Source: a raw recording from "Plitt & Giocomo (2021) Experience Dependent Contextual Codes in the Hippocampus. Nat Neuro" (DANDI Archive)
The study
Head-fixed mice run virtual linear tracks whose appearance is blended between two extremes (morph 0 and 1) while hippocampal CA1 is imaged through an implanted cannula. It asks how prior experience shapes the way CA1 represents position and context; "rare morph" mice trained mostly on the extremes, "frequent morph" mice on all blends equally.

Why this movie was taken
It is one of many sessions, not chosen for its content. Awake male frequent-morph mouse F3 (CaMKII-cre), two-photon, pyramidal cell layer; GCaMP6f (AAV1-CAG-FLEX) in excitatory neurons brightens as calcium rises. Left: fluorescence. Right: same field, rise above each pixel's clip median divided by local noise; active cells are bright spots, fine speckle is noise. Clip 0-44.95 s, 140 frames, about 0.32 s apart (5 raw frames averaged, then smoothed over neighbouring frames, so fast events are blurred); pixels binned, frames rigidly aligned, bleaching uncorrected, scale not recorded, orientation may be rotated or mirrored. Laps: 19 (morph 1) to 0.7 s; 20 (morph 1) 2.8-15.1 s; 21 (morph 1) 17.2-28.9 s; 22 (morph 0) from 40.0 s. Reward 11.3 s (359 cm). Main lick bouts 5.4-12.7, 20.4-25.7 and from 42.6 s. The mouse runs between laps too, including 28.9-40.0 s.

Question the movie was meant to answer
Which cells, if any, brighten, when, and does this relate to lap, track position, morph, running, licking or reward?

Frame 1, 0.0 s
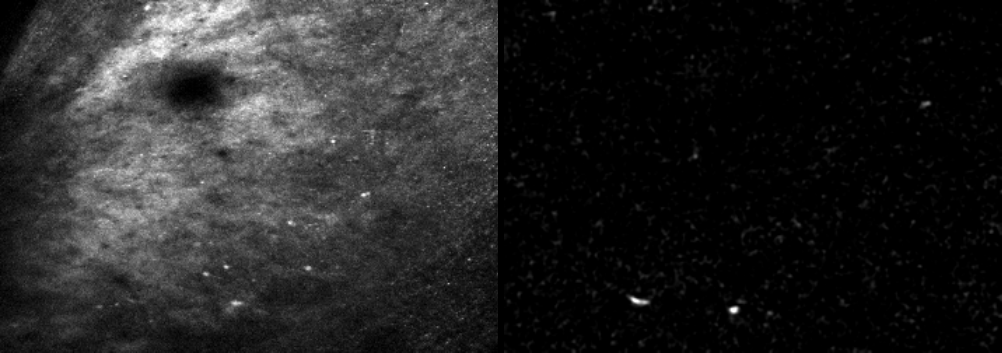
This is dorsal CA1 in a running mouse: a sheet of packed pyramidal cells whose GCaMP6f brightens when bursts of spikes let calcium into the soma and dendrites. Each cell combines input from CA3 and entorhinal cortex under tight inhibition, so few fire at any moment. In other work, many CA1 cells fire only at particular places ("place fields"), and changing the surroundings can shift or silence those fields (remapping). This clip spans three morph 1 laps and the start of a morph 0 lap, so it can hint at whether cells repeat at one position or follow context, running, licking or reward; single passes cannot settle this.

Right now the mouse is finishing lap 19, and the population is almost silent. Two compact structures stand well above their own medians: a curved, elongated one, and a rounder one beside a spot that is also bright in raw fluorescence. Both are probably somata or processes with calcium still raised from spikes, perhaps fired before the clip began. The central close-up holds only faint flecks and arcs near noise level. Diffuse fluorescence, probably mostly from neuropil and resting cells, fills the tissue, and the round dark gap is probably a blood vessel, which lacks indicator. Other persistently bright specks show no rise, so brightness alone does not mean firing.

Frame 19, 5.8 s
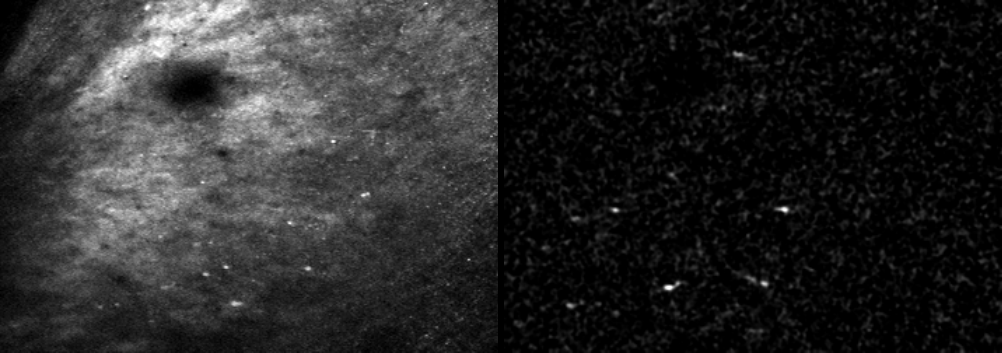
CA1 passes activity from one small group of cells to the next as the mouse ends lap 19, runs on between laps and enters lap 20. The elongated structure has faded by 1.0 s and its rounder neighbour by 1.9 s, a fall consistent with calcium being cleared after spiking stops. A different round cell is bright at 1.0 s, with weaker ones toward the right, and all are nearly gone by 1.9-2.3 s, when the field is almost silent although the mouse keeps running at about 50 cm/s.

Just after lap 20 starts, two other cells are up at 2.9 s. By 3.6 s a cell near the left edge lights with a tapering process, visible in raw fluorescence too; by 4.9 s it has gone and another soma-and-process just below it is bright. Calcium is probably raised in soma and proximal dendrite together. A lower cell stays up from 4.9 to 5.8 s, as several others join.

This turnover fits place-field firing, but time since lap start would look the same. The lower cell rises before licking starts at 5.4 s, though smoothing blurs onset. The denser speckle probably does not report single-cell firing.

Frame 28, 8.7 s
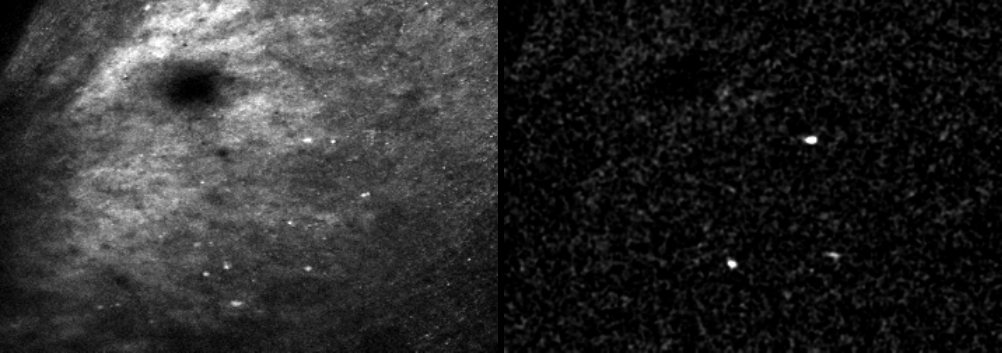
CA1 keeps handing activity from one sparse group of cells to the next as the mouse runs on through lap 20. The lower cell fades by 6.8 s, and the elongated cell to its upper right is nearly gone by 7.1 s. The soma that showed a process becomes a compact bright spot from 6.5 to 7.1 s, while two touching spots beside it peak near 6.8 s. These could be neighbouring cells or one soma around an indicator-poor nucleus. A lower-left cell, faint at 7.1 s, dominates at 7.8 s and is gone by 8.4 s, when two others are bright, with a faint streak nearby.

Brief spike bursts at successive track positions probably drive this relay. Licking continues throughout, so licking alone cannot explain which cell fires when; elapsed time or reward approach could. Reward has not yet arrived.

One of the two latest cells coincides with a persistently bright raw speck, so at least one such speck belongs to a responsive cell.

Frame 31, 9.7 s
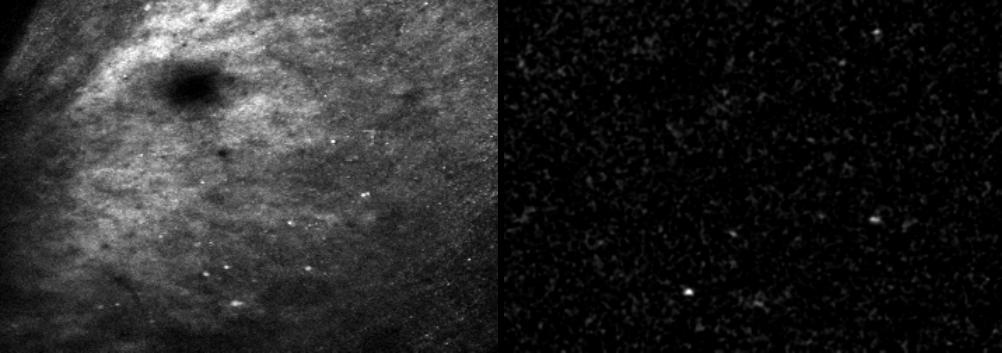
CA1 replaces its active group again within about a second as the mouse keeps running and licking in lap 20, before reward. The upper cell stays strong to 9.1 s, weakens by 9.4 s and is nearly gone by 9.7 s, in raw fluorescence too. This fall is probably calcium being cleared after its burst ended. The streak fades first, by 9.1 s.

The lower cell declines from 9.1 s while another just above it rises, peaks near 9.4 s and is faint by 9.7 s. These near neighbours peak at different moments, which fits other CA1 work where adjacent cells often have unrelated place fields. By 9.7 s a lower-left cell is strongest, with a weaker one at the right that began at 9.4 s and a faint spot higher up.

The lower cell's raw speck persists after its rise ends, so its transient rode on a high baseline, perhaps from strong indicator expression. Position, elapsed time and reward approach remain inseparable.

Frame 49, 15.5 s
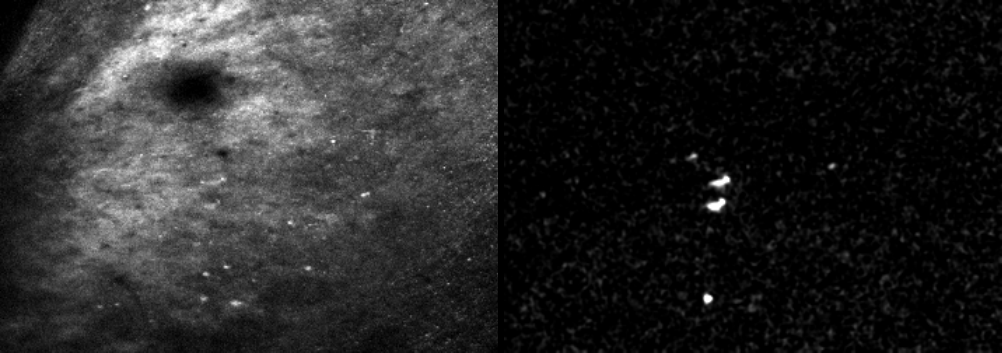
One CA1 cell now breaks the quick relay by staying raised for almost four seconds around reward. It is faint at 10.0 s, bright with a tapering process by 10.7 s, in raw fluorescence too, peaks near 11.0 s, sinks to about a third by 12.3 s, climbs again near 13 s and is gone by 14.6 s. Two peaks point to at least two bursts rather than one slow decay. The first rise precedes reward at 11.3 s, and the second comes as licking ends at 12.7 s and the slowed mouse speeds up again. Neither reward delivery nor licking alone explains both; a place field near here, reward anticipation or the change of speed could. Several weaker cells are up only near 11.6 s, just after reward, so they are better candidates for a delivery response, though one pass cannot show it.

A lower cell then lights by 14.6 s, before lap 20 ends, and stays up at 15.5 s. Two adjacent elongated structures, probably somata with processes, appear at 14.9 s and are strong by 15.2 s. That onset lies too close to the lap end at 15.1 s to separate the track end from the exit.

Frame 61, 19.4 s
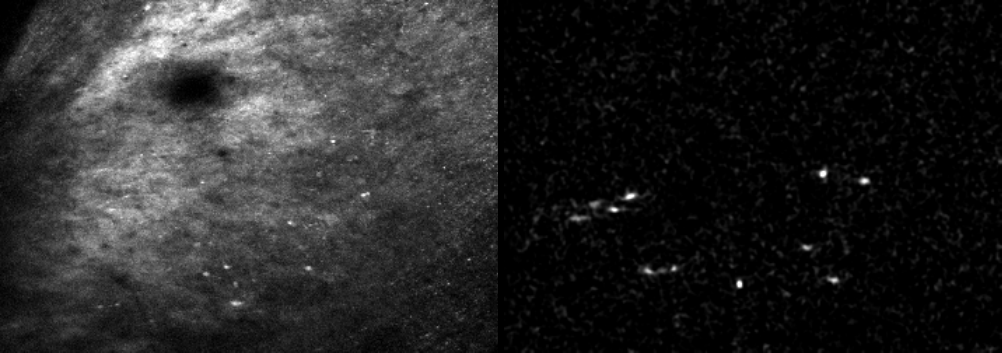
CA1 falls almost silent around the lap 20-21 transition, then recruits a new sparse group early in lap 21. The two elongated structures are only faint by 16.2 s, as their calcium is probably cleared, and the lower cell fades too. Three other spots, at the right, below and far lower left, are briefly up then, so the interval between laps is not entirely silent.

Only faint spots remain from 16.8 to 18.1 s. One is the round lower cell, which becomes strong by 18.8 s along with a right-hand cell and thin structures at the left. By 19.4 s the right-hand cell is weaker, a neighbour is up, and more left-hand structures, probably somata or processes, have joined.

This recruitment precedes licking at 20.4 s, so that bout did not trigger it. Two of the left-hand structures match, in place and shape, a pair that was weakly up at 5-7 s in lap 20, but the round lower cell and the right-hand cell were silent throughout lap 20. Early-track place firing is therefore not simply repeated between these two morph 1 laps. The mouse is running at its fastest here, about 68 cm/s, so speed could also contribute.

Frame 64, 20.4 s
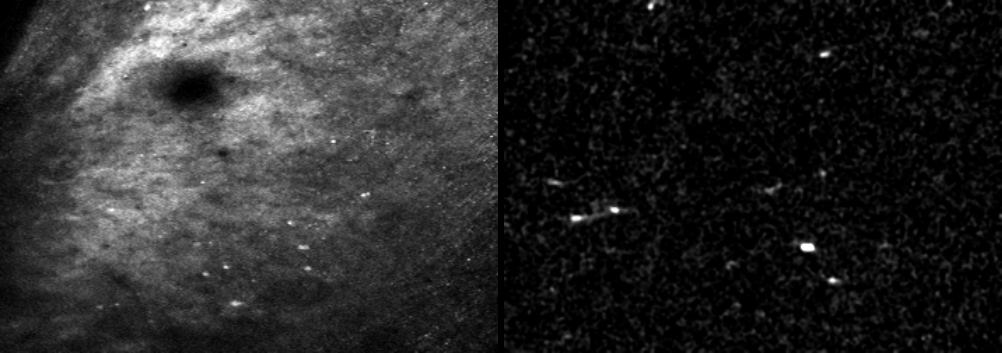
CA1 lets part of its early-lap group fall quiet while one cell mounts the strongest response, as the mouse runs on through lap 21 (morph 1). The round lower cell and the far-right cell are already faint by 19.7 s and the lower-left pair is nearly gone by 20.0 s, as calcium is probably cleared after their bursts. The far-right cell's neighbour stays strong to 20.0 s, then fades.

The strongest cell, faint at 19.4 s, surges by 19.7 s and stays high to 20.4 s, in raw fluorescence too, so it probably fired a strong or repeated burst. The cell below it holds a steadier signal. On the left, two linked spots outlast their neighbours; they also rose together at 5-7 s in lap 20, so they may be parts of one cell or two cells sharing input. A cell near the top rises gradually.

The strongest cell surges before licking begins at 20.4 s, about 2.5 s into the lap. Lap 20's lower cell rose at a similar moment, but it lies elsewhere in the field, and the strongest cell here was silent at the matching stage of lap 20. This response is therefore not a repeat across the two laps.

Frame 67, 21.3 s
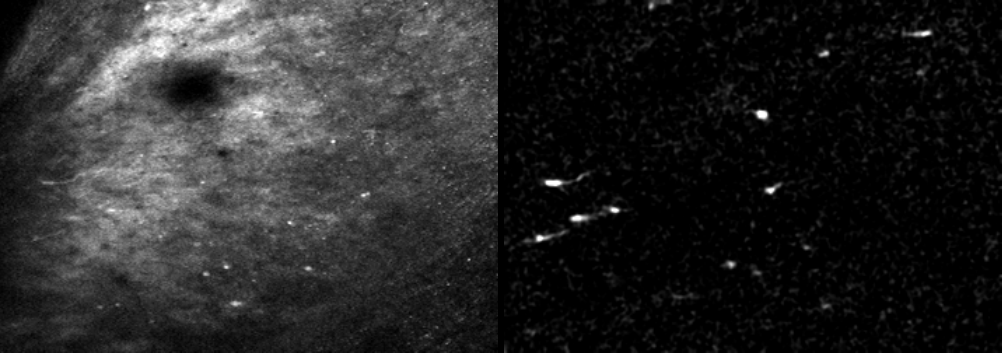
CA1 swaps in a new, larger group of cells within about 0.6 s as the mouse runs on through lap 21 and begins a lick bout. The previously strongest cell dims steadily from 20.7 s and is almost gone by 21.3 s, while the cell below it is already faint at 20.7 s; both are probably clearing calcium after firing.

A left-hand soma and a central one, both faint at 20.4 s, are strong by 20.7 s, each with a process. The left one's long, wavy process also shows in raw fluorescence, so calcium probably rose in a dendrite too. A lower cell peaks at 20.7-21.0 s; it is the one on a persistently bright speck that fired at 8.7 s in lap 20. Then the mouse was near 290 cm and about three seconds into licking; now it is near 230 cm with licking just begun, so this cell keeps neither a fixed place nor a fixed lag from licking. Later joiners are a streak at the upper right, another left-hand structure, and a round cell strong by 21.0 s.

This wave coincides with lick onset, as did recruitment in lap 20, so licking and position are confounded. Staggered onsets make a single shared lick signal less likely.

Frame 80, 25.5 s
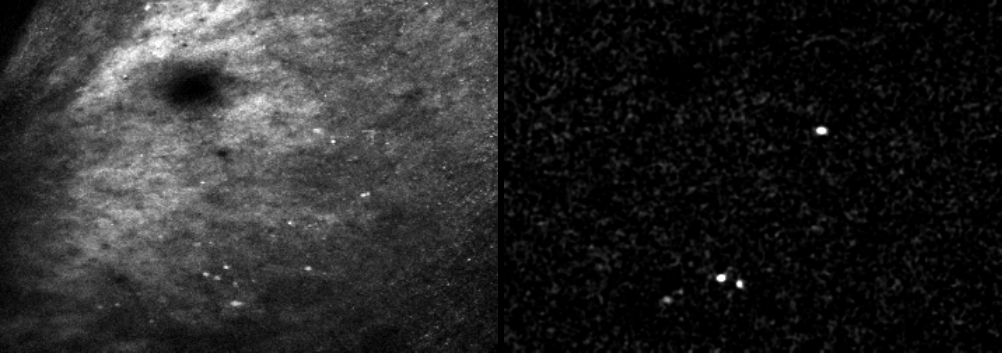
CA1 finishes the wave that began near lick onset, falls almost silent mid-lap, then recruits a new small group late in lap 21. By 22.0 s the round cell is faint and a central cell with branching processes is strong; at 22.6 s an upper-right cell surges with its process, in raw fluorescence too. It shrinks to a small spot by 23.3 s, when a lower-left pair and other scattered cells are up.

The two linked spots last about five seconds, so sustained calcium is not unique to the reward period. The right one is nearly gone by 23.3 s while the left persists, yet their signals otherwise rise together in both laps.

The near-silence at 24.3 s falls within the lick bout, as the mouse slows to about 13 cm/s, so licking alone does not keep the population active. The cell that stayed raised around reward in lap 20 is silent as the mouse again slows and licks past the same place, so position, slowing and licking do not suffice for it. Two lower cells light by 24.9 s; one fades by 25.5 s as the survivor's neighbour and a right-hand cell become strong. That neighbour is the round cell from early in this lap, and the right-hand cell fired between laps 19 and 20, so a single place field per cell does not explain them.

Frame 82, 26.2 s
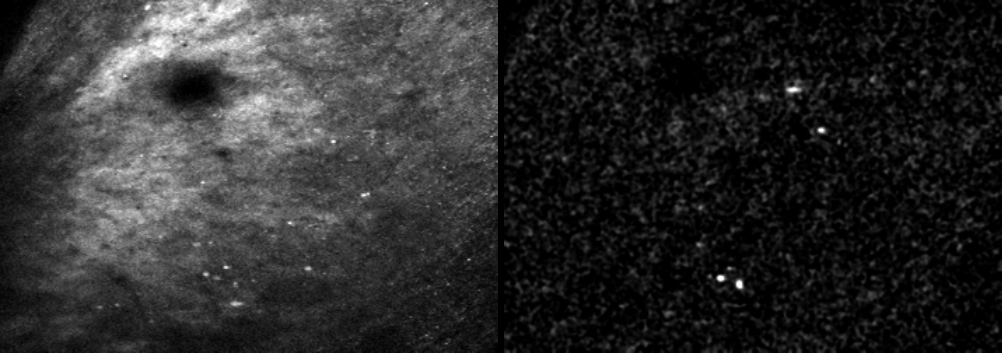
CA1 keeps two lower cells active while a right-hand cell weakens and a new one joins, late in lap 21 as the lick bout ends at 25.7 s. The right-hand cell holds to 25.9 s, then falls to about half by 26.2 s, probably clearing calcium after its burst. The faint lower-left cell is already nearly gone by 25.9 s. An elongated structure above the right-hand cell lights only by 26.2 s, perhaps a soma or process.

The right member of the lower pair is still near its plateau across the end of licking, so ongoing licking is not needed for its signal. The left member peaked near 25.2 s and has lost almost half, so its burst is probably already over. The mouse has just passed the place, near 359 cm, where reward came in lap 20. No reward is listed in this lap, so an expected reward could matter, but neither lower cell was active around that reward, and position and time remain confounded.

The faint tissue-wide rise, about 2%, does not extend to the vessel and could be neuropil activity. The tissue's fixed texture stays unchanged, which makes a focus shift less likely.

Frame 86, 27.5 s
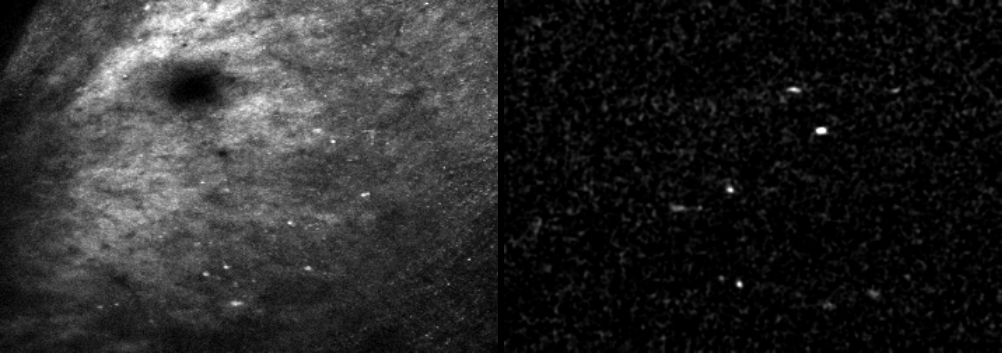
CA1 reactivates one cell late in lap 21 while its partners hand over, as the mouse speeds up again after its main lick bout. The right-hand cell falls to about a third by 26.5 s, then climbs from 26.8 s and is strongest again at 27.2-27.5 s, when it also reappears in raw fluorescence. A second burst probably drove this, so its earlier fall was only a brief lull, perhaps within one broad place field.

The elongated structure above it peaks at 26.5-26.8 s and weakens by 27.5 s. This near-opposite timing accompanies the tissue-wide rise and its subsiding, but the right member of the lower pair stays steady and the tissue's fixed texture does not shift, so separate bursts are likelier than a change of focus. The left member fades through the lull and is almost gone by 27.5 s, when the right one dims too.

Two central spots joined by a thin bridge, perhaps a soma and its process, peak near 26.8 s and fade as a nearby cell lights by 27.5 s. A brief lick bout at 27.3-27.5 s comes after all but that last rise has begun, so licking cannot drive most of them; position and elapsed time still could.

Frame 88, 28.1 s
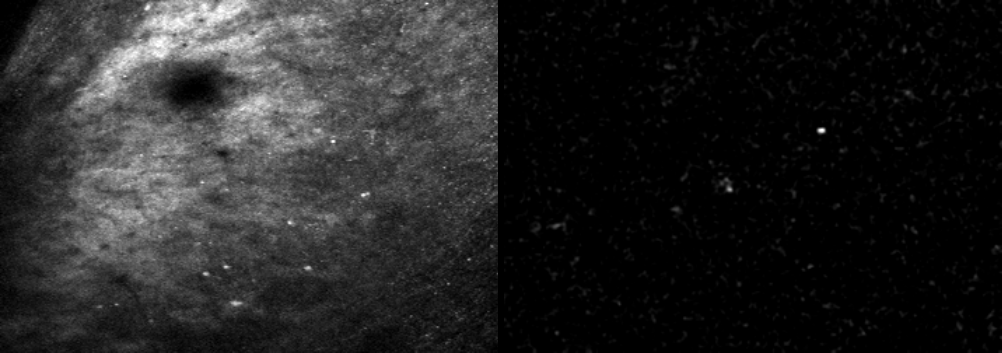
CA1 quiets in the last second or so of lap 21, as most of its late-lap group falls silent and no strong new cell replaces it. The elongated structure and the remaining member of the lower pair are nearly gone by 27.8 s, while the central cell holds until then and shrinks to a weak spot with faint flecks around it by 28.1 s. These staggered falls suggest that each cell stopped firing separately and is clearing its calcium.

The right-hand cell alone stays clear, but its spot shrinks and it has already lost its prominence in raw fluorescence, so its second burst has probably ended and calcium is decaying. Two faint left-hand structures by 27.8 s remain too weak to call firing confidently.

The mouse has not yet left the track, so this lull precedes the lap's end. Its main lick bout ended more than two seconds earlier, and although a brief lick at 27.3-27.5 s comes just before the lull, the elongated structure and the left lower cell were already fading. Position and elapsed time still cannot be separated.

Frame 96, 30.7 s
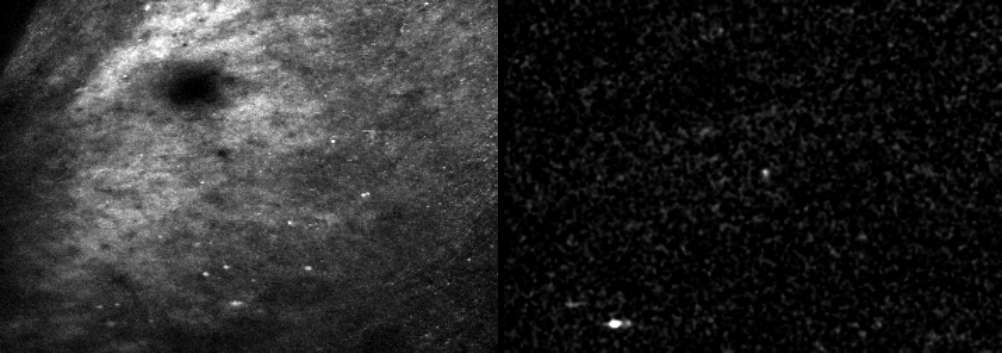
CA1 breaks its late-lap lull at the lap 21 end by recruiting the same elongated pair that lit as lap 20 ended: both members match in place and shape. The upper member is up by 28.5 s, before the lap ends at 28.9 s, so the faint flecks at 28.1 s were probably its onset. The lower joins strongly by 28.8 s, then a right-hand cell by 29.1 s, while the earlier right-hand cell vanishes. All three hold to 29.8 s and fade sharply by 30.4 s, as bursting probably stopped and calcium was cleared. A lower-left cell then lights, stays bright at 30.7 s, and a small central spot appears.

Only the pair repeats. The right and lower-left cells here lie apart from those that rose after lap 20, and the lower cell that led the pair then is now barely raised. The pair was also silent through the last 0.7 s of lap 19, another morph 1 lap, so it repeats at two of three track ends. No reward or licking precedes its rise; one brief lick comes at 29.4 s. The early onset favours the track's end over the exit itself, but similar lap durations leave elapsed time possible. In other work, cells tied to the track over-represent its ends (PMC12229899).

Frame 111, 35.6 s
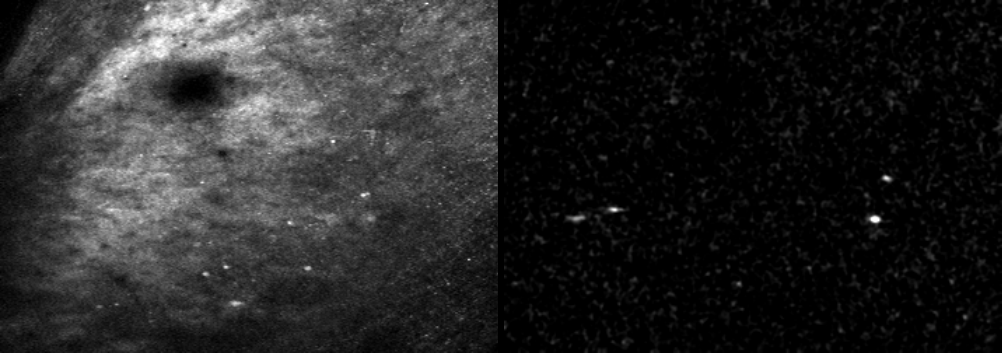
CA1 keeps recruiting cells one or a few at a time with no lap under way, and several are cells already seen firing on the track. The lower-left cell stays bright to 31.7 s and is almost gone by 32.3 s, as its calcium is probably cleared. A strong upper-right cell, visible in raw fluorescence too, and a weaker central soma-and-process are up at 31.4-31.7 s and gone by 32.3 s. The upper-right one is the top cell that rose around lick onset in lap 21.

Near-silence follows: one right-hand cell lights at 33.0 s and is faint by 34.0 s. A different right-hand cell is strong by 34.6 s and holds to 35.6 s; it was up at 9.4-10.3 s in lap 20. By then its upper neighbour and the two linked left-hand spots, active in both laps 20 and 21, have joined.

So neither progress along a lap nor licking is needed for these cells to fire. The mouse runs throughout this unusually long gap, so running alone does not keep the population active. In other work, hippocampal cells mark time or distance run on a treadmill (PMC10712950). That could apply here, but visual input between laps is not recorded, and one gap cannot show repetition.

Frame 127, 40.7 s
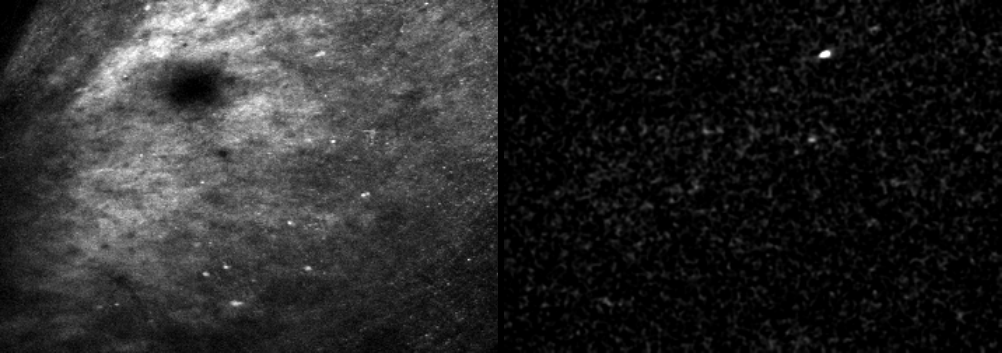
CA1 keeps handing activity between small groups through the end of the long between-lap gap, falls silent, then recruits one strong cell as lap 22 (morph 0) begins. The right-hand pair and left-hand structures have mostly faded by 36.5 s, when a lower-central trio is bright. All three dim by 37.2 s, but the lowest, up since 35.9 s, is bright again at 38.2 s without its partners, so their overlap is not one fully shared event. It is the round lower cell that fired early and late in lap 21.

A right-central soma with a process surges by 38.2 s, in raw fluorescence too, and is faint by 39.1 s, probably after a short burst; it rose weakly just after reward in lap 20. Lap 20's lower cell is also weakly up again, at the lower left. By 39.8 s the field is nearly silent although the mouse is running.

The upper cell strong at 40.7 s, also in raw fluorescence, precedes licking. It is the top cell of lap 21, where it rose near 150-230 cm; now it fires within the first 40 cm, and it fired between laps too. It is therefore not specific to morph 0, and its firing does not follow one track position. The weak widespread speckle could be neuropil activity.

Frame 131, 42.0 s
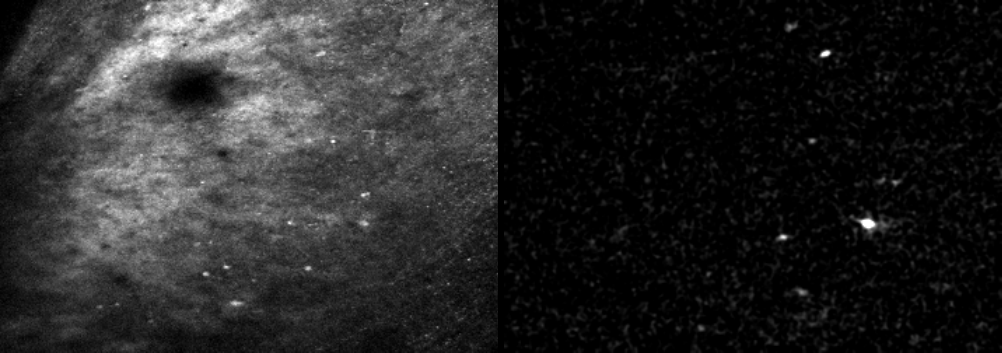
CA1 adds cells one after another in the first two seconds of lap 22 (morph 0), and one of them mounts by far the strongest response. The upper cell peaks near 41.1 s and has lost about 40% in raw fluorescence by 42.0 s, so its burst has probably eased while calcium clears slowly. A central cell peaks at 41.1 s, when a right-hand cell also lights. Both are weak by 42.0 s, consistent with brief bursts followed by calcium clearance. The central one is the cell that was strong at 8.7 s in lap 20, near 290 cm; now the mouse is near 35 cm.

The strongest cell appears at 41.4 s, surges by 41.7 s and holds to 42.0 s, emerging in raw fluorescence where little showed before. Fine extensions around its soma suggest calcium in proximal dendrites, though out-of-focus light could add to the halo. A smaller cell to its left rises more gradually, and a lower one stays weak.

All of this precedes licking at 42.6 s and any reward, so neither triggered it. Early-track position or time since lap start could. The strongest cell was silent in both morph 1 laps, but one pass cannot establish a morph 0 preference. The widespread speckle has subsided as these cells rise, so they do not simply follow it.

